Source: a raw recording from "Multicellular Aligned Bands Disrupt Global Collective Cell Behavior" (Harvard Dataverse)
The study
The authors confine primary pig aortic valve interstitial cells to circular collagen islands, nominally 400 µm across, microcontact-printed on polyacrylamide gels of about 20 kPa, and follow how the cells behave as a group. The archive also holds islands imaged daily, untreated or with calcium depleted by EDTA.

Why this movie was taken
It is one of several 24 h time-lapses of untreated islands, which add finer time resolution to the daily images. Cell type is inferred from the paper because the files are unlabelled. Grey is phase contrast; red, where present, is the authors' overlay, inferred to be propidium iodide (nuclei of dead cells), reportedly applied at the start. Red is uncalibrated, so fading does not mean recovery or clearance. There are 50 frames, inferred to be 30 min apart (0 to about 24.5 h), at about 1 µm per pixel; no clock or scale is recorded. Culture age at the start is unknown and no stimulus is recorded. The crop follows the island; black margins lie outside the camera field, may move, and hide much of the island in the first frame. Abrupt whole-frame focus or shading changes are artefacts. Grey was divided by each frame's median. The recording was not chosen for what it shows and may be uneventful.

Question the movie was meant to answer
How do the shape, alignment, position and survival of cells in a confined island change, if at all, over about a day?

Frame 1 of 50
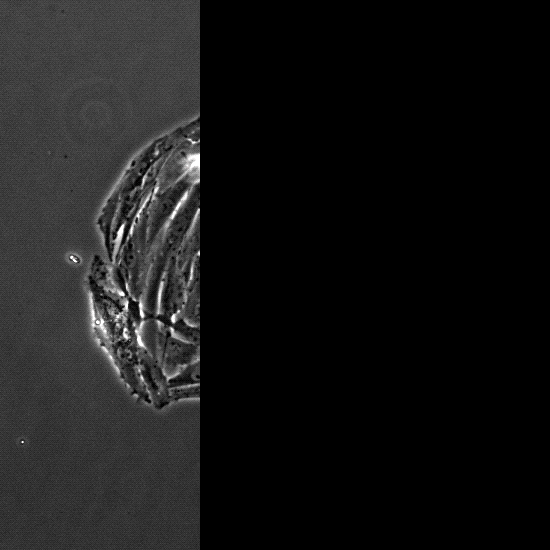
Valve interstitial cells are the fibroblast-like cells that maintain the aortic valve's matrix, and when activated they become contractile myofibroblasts. Here they can adhere only to a collagen disc on a gel soft enough to deform. Actomyosin inside each cell pulls on integrin adhesions and, through cell-cell contacts, on its neighbours, so the island can act as one tensed sheet. In other confined spindle-cell cultures, crowding and a curved boundary align the cells, and tension is often concentrated near the edge. The movie asks whether a day of such mechanics changes alignment, position or survival.

The visible part of the island is already spread and organised, so attachment happened before filming. Edge cells stretch along the circular boundary, while inner cells form long, nearly parallel spindles, separated by phase-bright borders. Order breaks down toward one end, where thin dark processes cross between broader, flatter cells, and a notch interrupts the rim. Straight stretches of edge there suggest cells pulled taut between adhesions, though force is not measured. One very bright spot among the upper cells is probably a thicker or rounding cell. No propidium iodide signal appears in this portion; most of the island lies outside the camera field, so its overall survival and alignment cannot yet be judged.

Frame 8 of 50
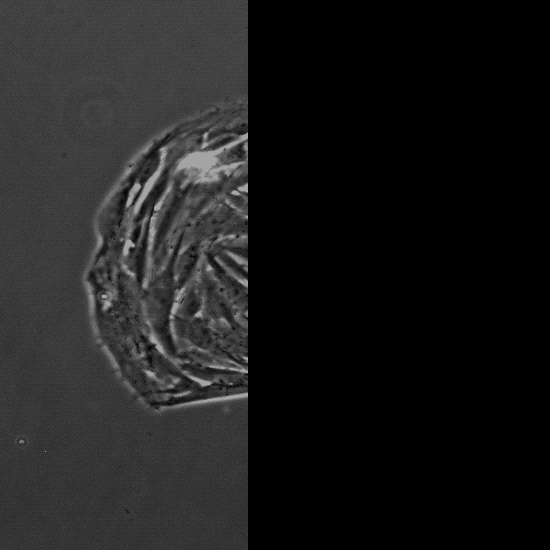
The island's cells are rearranging quickly inside an almost fixed outline, so the adhesive boundary holds while cell-cell arrangement stays fluid. The rim cells on either side of the notch close most of it within about two hours, leaving a shallow dent, probably by spreading lamellae over free collagen and joining. The dark crossing processes disappear within the first hour, and long cells then curve around that side, extending rim-parallel order into the formerly disordered end. Farther in, the nearly parallel spindles give way to cells meeting at sharp angles, so alignment has not improved everywhere.

The bright area near the upper rim persists and spreads along neighbouring cells, which favours thickened or overlapping cells over the single rounding cell I suggested as an alternative. Round bodies appear there at frame 6 and are gone by frame 7; mitosis is possible, but no daughters can be identified. The straight lower edge still suggests tension. No propidium iodide signal is visible in the exposed part.

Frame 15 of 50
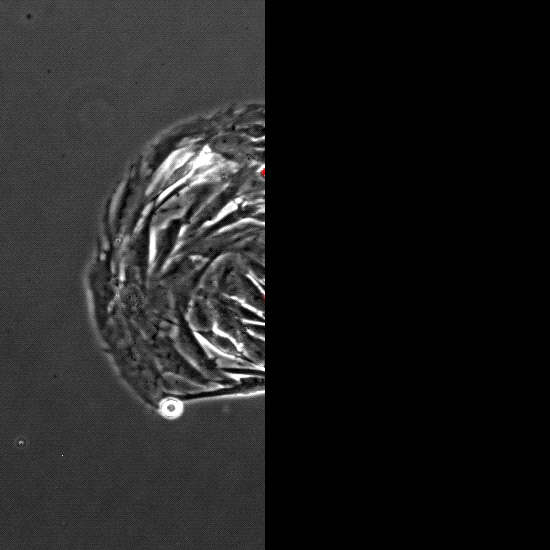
The island's cells keep trading places inside a nearly fixed outline, and the rim-parallel order I described on the formerly notched side proves temporary. The long arc of cells there breaks up between frames 9 and 13 and gives way to broad, flat cells with faint borders, one with a granular centre that is probably perinuclear vesicles. Neighbouring spindles now point obliquely into this zone instead of following the rim. Probably the spindles slid or retracted and the cells left there spread over the freed collagen, so the boundary guides alignment without locking it. Farther in, spindles separated by bright borders become more locally parallel. The straight lower edge persists.

Two propidium iodide spots at the cut edge indicate dead cells, but they appear as the field exposes more island, so their time of death is unknown. A round, propidium iodide-negative body travels about 50 µm along the lower edge in 30 minutes. That is faster than such cells usually crawl, and it stays round, so it is probably a loose cell drifting over non-adhesive gel, of unknown origin.

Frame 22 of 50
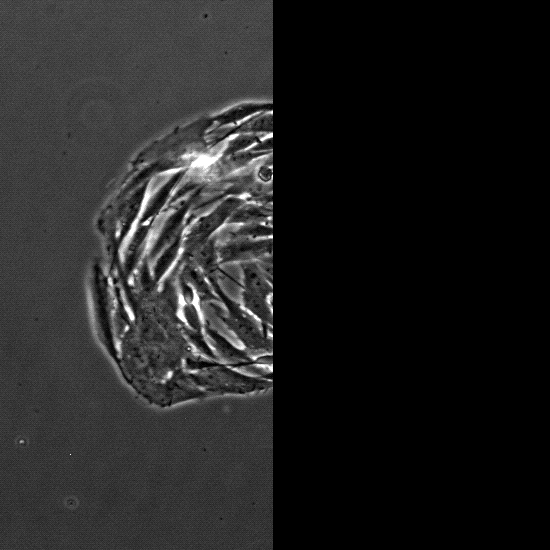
The island is probably renewing its cells as well as reshuffling them. A round, halo-bright cell at the upper border of the broad flat cells at frame 18 is replaced 30 minutes later by two mirror-image compact cells lying end to end, which lose their bright outlines by frame 20. This is most likely a division followed by respreading. A blebbing, bright cell on the inner border of the same flat cells repeats the sequence, giving two compact bodies between frames 21 and 22. At frame 16, two touching round bodies beside the bright upper patch may be another division. Two bodies joined by a thin beaded strand farther in are more ambiguous and are lost among neighbours by frame 17.

The round body at the lower rim flattens against the edge by frame 17 and then merges with it, so it was probably a viable cell that re-adhered. Outside the broad flat cells, a long spindle now hugs the boundary, restoring some rim-parallel order, although a small indentation opens at its upper end. Inner spindles remain oblique.

Propidium iodide fades from the exposed dead cell between frames 17 and 21 while its round remnant stays, so signal loss here means neither recovery nor clearance. No new dead cell is visible.

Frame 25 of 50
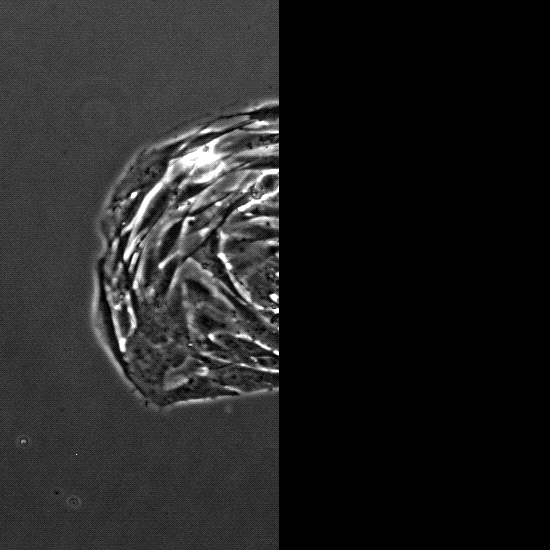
The island's cells are consolidating into curved bands. The two compact bodies I read as daughters separate within 30 minutes, then darken, flatten and lose their bright outlines by frame 25. This strengthens the case for division: after mitosis, daughters rebuild adhesions and spread back into the layer.

Along the upper rim, the broad cell with a frayed border at frame 22 gives way to long, thin cells lying along the edge, so rim-parallel order increases there. The lower spindle still hugs the boundary, and the dent at its upper end becomes shallower. Farther in, spindles now meet in a clear V beside the broad flat cells, one arm following the upper arc and the other slanting toward the lower edge. Probably neighbours align locally but cannot match both directions, leaving a comet-like defect, as in other confined spindle-cell layers.

The dead cell's remnant appears to shift a few tens of micrometres, probably carried by moving cells. No propidium iodide signal is visible.

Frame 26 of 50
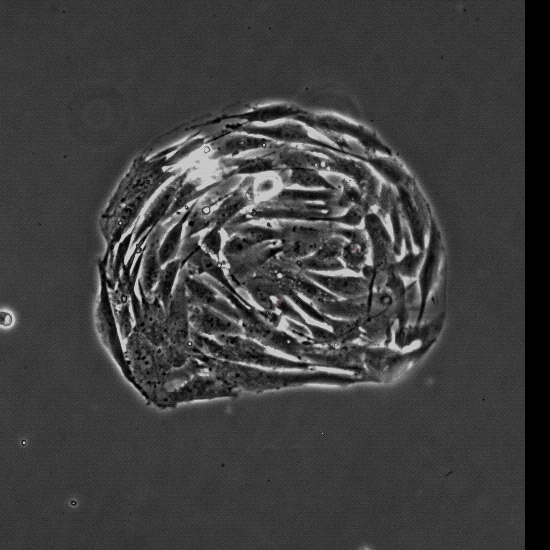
The island can now be judged almost whole, and its cells are organised as curved outer bands around an inner block of differently oriented spindles. Long cells follow the rim across the top and down the far side, while core cells run straight across or slant. On the far side, core spindles meet rim-parallel cells almost at right angles, opposite the persistent V. Two such mismatches suit a confined layer whose boundary dictates edge orientation but not the core's; similar paired defects form in other spindle-cell discs. Most of this is newly exposed, not newly formed.

The lower margin is straight along most of its length, probably from tension, although an imperfect collagen print could also explain it.

Near the upper core, one cell shows a thick, bright halo and may be rounding; sharper focus may exaggerate this. Faint propidium iodide marks the old remnant and at least two other core sites, so there are few clearly dead cells, with unknown times of death. A round body newly beside the island is probably a drifting cell of unknown origin.

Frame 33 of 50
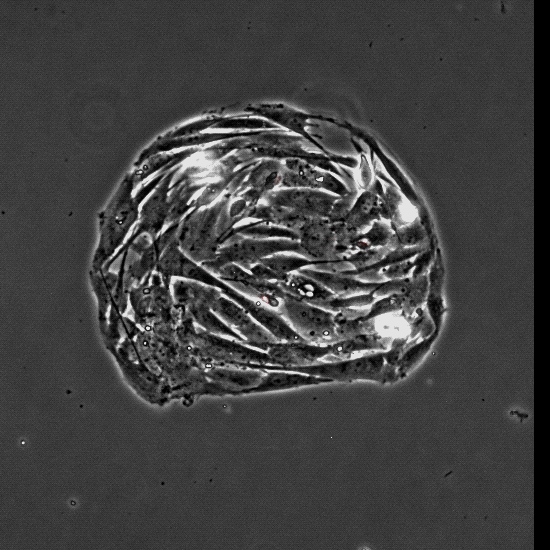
The island's cells are turning over and reorienting together. On the far side, the broad band of rim-parallel cells thins as crosswise core spindles extend closer to the boundary, so the right-angle mismatch I described shifts outward. Probably core cells recruit neighbours into their alignment while a thin rim layer still follows the edge. The V opposite persists.

Several cells round up, and at least three become pairs, most likely by division. Beside the upper bright patch, one round body becomes two between frames 27 and 28. Next to the V, a cell that rounds at frame 28 is a tight pair at frame 30 and has flattened by frame 31. In the upper core, an oval cell gives way to a bright pair at frame 32, which flattens by frame 33. A bright pair also appears near the lower far rim at frame 33. A lower core cell that rounds at frame 29, leaving a smooth space beside it, has no clear outcome. The bright body at the lower far rim at frame 28 flattens against it by frame 29, perhaps a drifting cell attaching.

A gap opens inside the upper far rim between frames 31 and 32 and enlarges, bridged by a thin marginal cell, which suggests neighbours retracting under tension. Faint propidium iodide stays with the known remnants, so no new death is evident.

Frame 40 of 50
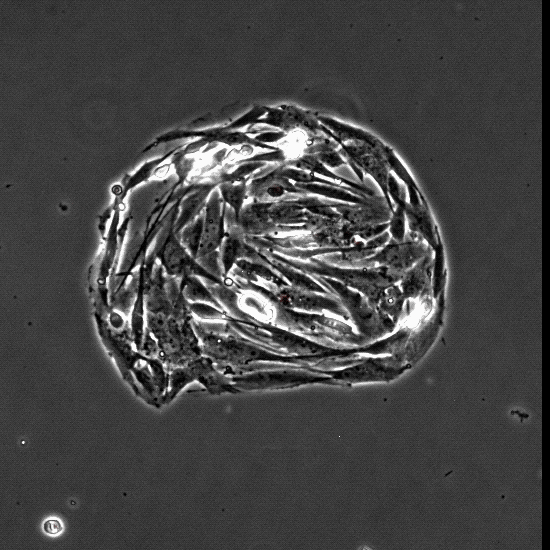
The island's cells close one opening while others form, so the sheet keeps repairing and retracting within its adhesive boundary. At the edge of the upper far rim gap, a cell brightens and rounds at frame 34 and two compact cells occupy its place at frame 35. Cells then crowd into the gap and fill most of it by frame 37, so daughters of a local division probably help close it, and long cells line that rim in a thicker band. The outward shift of the right-angle mismatch there was therefore temporary, at least in the upper part. Near the lower far rim, the bright pair of frame 33 separates and flattens by frame 35, as dividing cells do.

On the opposite side, upright spindles now meet crosswise core cells well inside the island, so the V-like mismatch has probably moved inward. By frame 40, a space opens behind the upper rim there, spanned by thin cells, and a notch cuts the lower margin; neighbours pulling away under tension would explain both.

In the core, a bright pair appears by frame 38, flattens at frame 39 and is elongating along its neighbours at frame 40, most likely daughters spreading after division. Another core cell rounds up at frame 40, outcome unknown.

Faint propidium iodide remains at roughly the known core sites. A small round body that appears on the upper rim at frame 35 carries a trace of it too, so it is probably a dead remnant, though it could have drifted in.

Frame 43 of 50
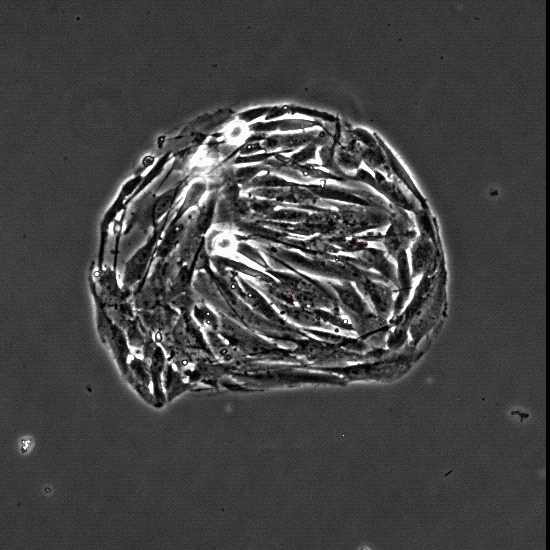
The island's cells keep dividing while its openings begin to close again, so turnover and repair run together. In the lower core, a newly rounded cell at frame 41 becomes a tight pair at frame 42 that is no longer bright by frame 43, which is best explained by division and quick respreading. The cell that was round at frame 40 elongates and flattens, but its daughters cannot be told apart. A compact cell at the inner end of the V then rounds up, as does another near the upper rim. Mitotic rounding briefly frees a cell from its neighbours' alignment, but no outcome is visible yet.

A flat cell with a visible nucleus spreads into the space behind the upper rim by frame 43, although part of it stays open, and the lower notch becomes shallower. Core spindles form a tighter fan from the V toward the far side, where upright rim cells maintain the mismatch. The small, weakly propidium iodide-marked body advances along the upper rim, about 40 µm in 90 minutes, probably a dead remnant carried by rim cells.

Propidium iodide fades at the upper core remnant; no new death is evident inside the island.

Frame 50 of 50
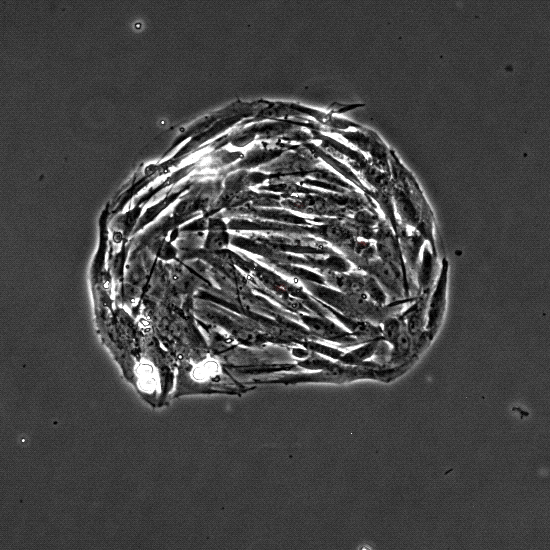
The island's cells end the day still dividing while the core fan tightens inside a restored outer band. The rounded cell at the V's inner end becomes a bright pair by frame 45 and flattens by frame 47. Under the upper rim, the rounded cell of frame 43 gives way to two elongated bodies at frame 44, and a second cell, round at frame 44, is a pair at frame 45. A cell on the bright upper patch rounds at frame 45 and shows two centres at frame 46. At the lower end, two more cells round up across frames 48 and 49 and become pairs by frame 50. Most of these are probably divisions.

Once the upper cells respread, long cells join a thick, nearly continuous band over the top and down the far side, and cells fill the space behind the opposite rim. The lower notch deepens again at frames 44 and 45, then fills by frame 47. Inside the band, core spindles become more parallel than at any time since the whole core was exposed, so the mismatch with the rim sharpens rather than resolves. A thin spindle overhangs the upper rim, perhaps a loosely attached cell. The small remnant on the rim drifts back the way it came, which suits passive carriage.

Propidium iodide brightens slightly again at the upper core remnant, so its earlier fading was only fluctuation; no new death is evident. Over the day, the outline barely moves while cells inside keep reorienting and dividing.

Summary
The valve interstitial cells form a spread, probably contractile sheet confined to an adhesive disc. The boundary holds the outline nearly fixed while cells inside slide, retract, respread and divide. Rim cells largely close a notch by 3.5 h, and their new rim-parallel arc breaks up between 4 and 6 h. By 12 h, long cells line the visible upper rim again, and inner spindles meet in a V beside broad, flat cells. At 12.5 h almost the whole island is exposed, showing curved outer bands around a differently oriented core. A far-rim gap opens by 15.5 h and largely fills by 18 h, soon after a likely division at its edge; a space behind the opposite rim and a lower notch are visible at 19.5 h, shrink by 21 h and are filled by about 23.5 h. Rounded cells give way to flattening pairs about a dozen times from 8.5 h onward, most likely divisions. By 24.5 h, a thick band over the top and far side surrounds a tight fan of core spindles. Tension probably drives the openings, but force is not measured.

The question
The movie answers partly. Shape: the outline, including its straight lower edge, changes little apart from transient notches; island area stays within a few percent after frame 26. Alignment: rim-parallel order is lost and regained locally but, averaged over the whole rim, ends about where it was at frame 26: recovered on the far side, weaker along the lower margin. The core changes more: its spindles become clearly more parallel between frames 26 and 50 (order about 0.45 to 0.7, where 1 is perfectly parallel), so the mismatch with the rim persists. Position: cells and remnants shift locally by tens of micrometres, without visible displacement of the whole island. Survival: a few propidium iodide-marked remnants persist, and no new death is evident inside the island; one small, weakly marked body appears on the rim at 17 h, of unknown origin. Fading dye, reportedly added only at the start, could miss later deaths, and its signal also vanishes for several frames midway in sister islands. The hidden far side limits conclusions before frame 26, and this is one island of unknown age.

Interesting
1. *A bright upper patch persists in almost the same place for 24.5 h while neighbours rearrange, and rounded cells appear on or beside it repeatedly (frames 6, 16, 27–28, 34, 45–46).* It could be a stable multilayer or early aggregate; a flaw in the gel is an alternative. Confidence: high for persistence, low for cause. Confocal stacks of nuclei and actin would test thickness; imaging the gel after removing cells would test for a flaw.

2. *Division continues under confinement without outward growth, while the core becomes more parallel.* Cells may become denser, narrower or layered, and crowding may improve their alignment. Confidence: high for several divisions, low for net density and for the link. Labelled nuclei would give lineages and counts; blocking division would test its effect on alignment.

3. *Some likely divisions occur beside the V and the broad, flat cells (frames 18–19, 21–22, 28–30, 43–47, 48–50).* Orientation mismatches might favour division; in fibroblasts on ridges that impose defects, modelling suggests that division depending on cell shape explains density differences there (PMC10372565). But divisions also occur elsewhere. Confidence: low. Mapping divisions against orientation and traction across many islands, compared with randomised positions, would test this.

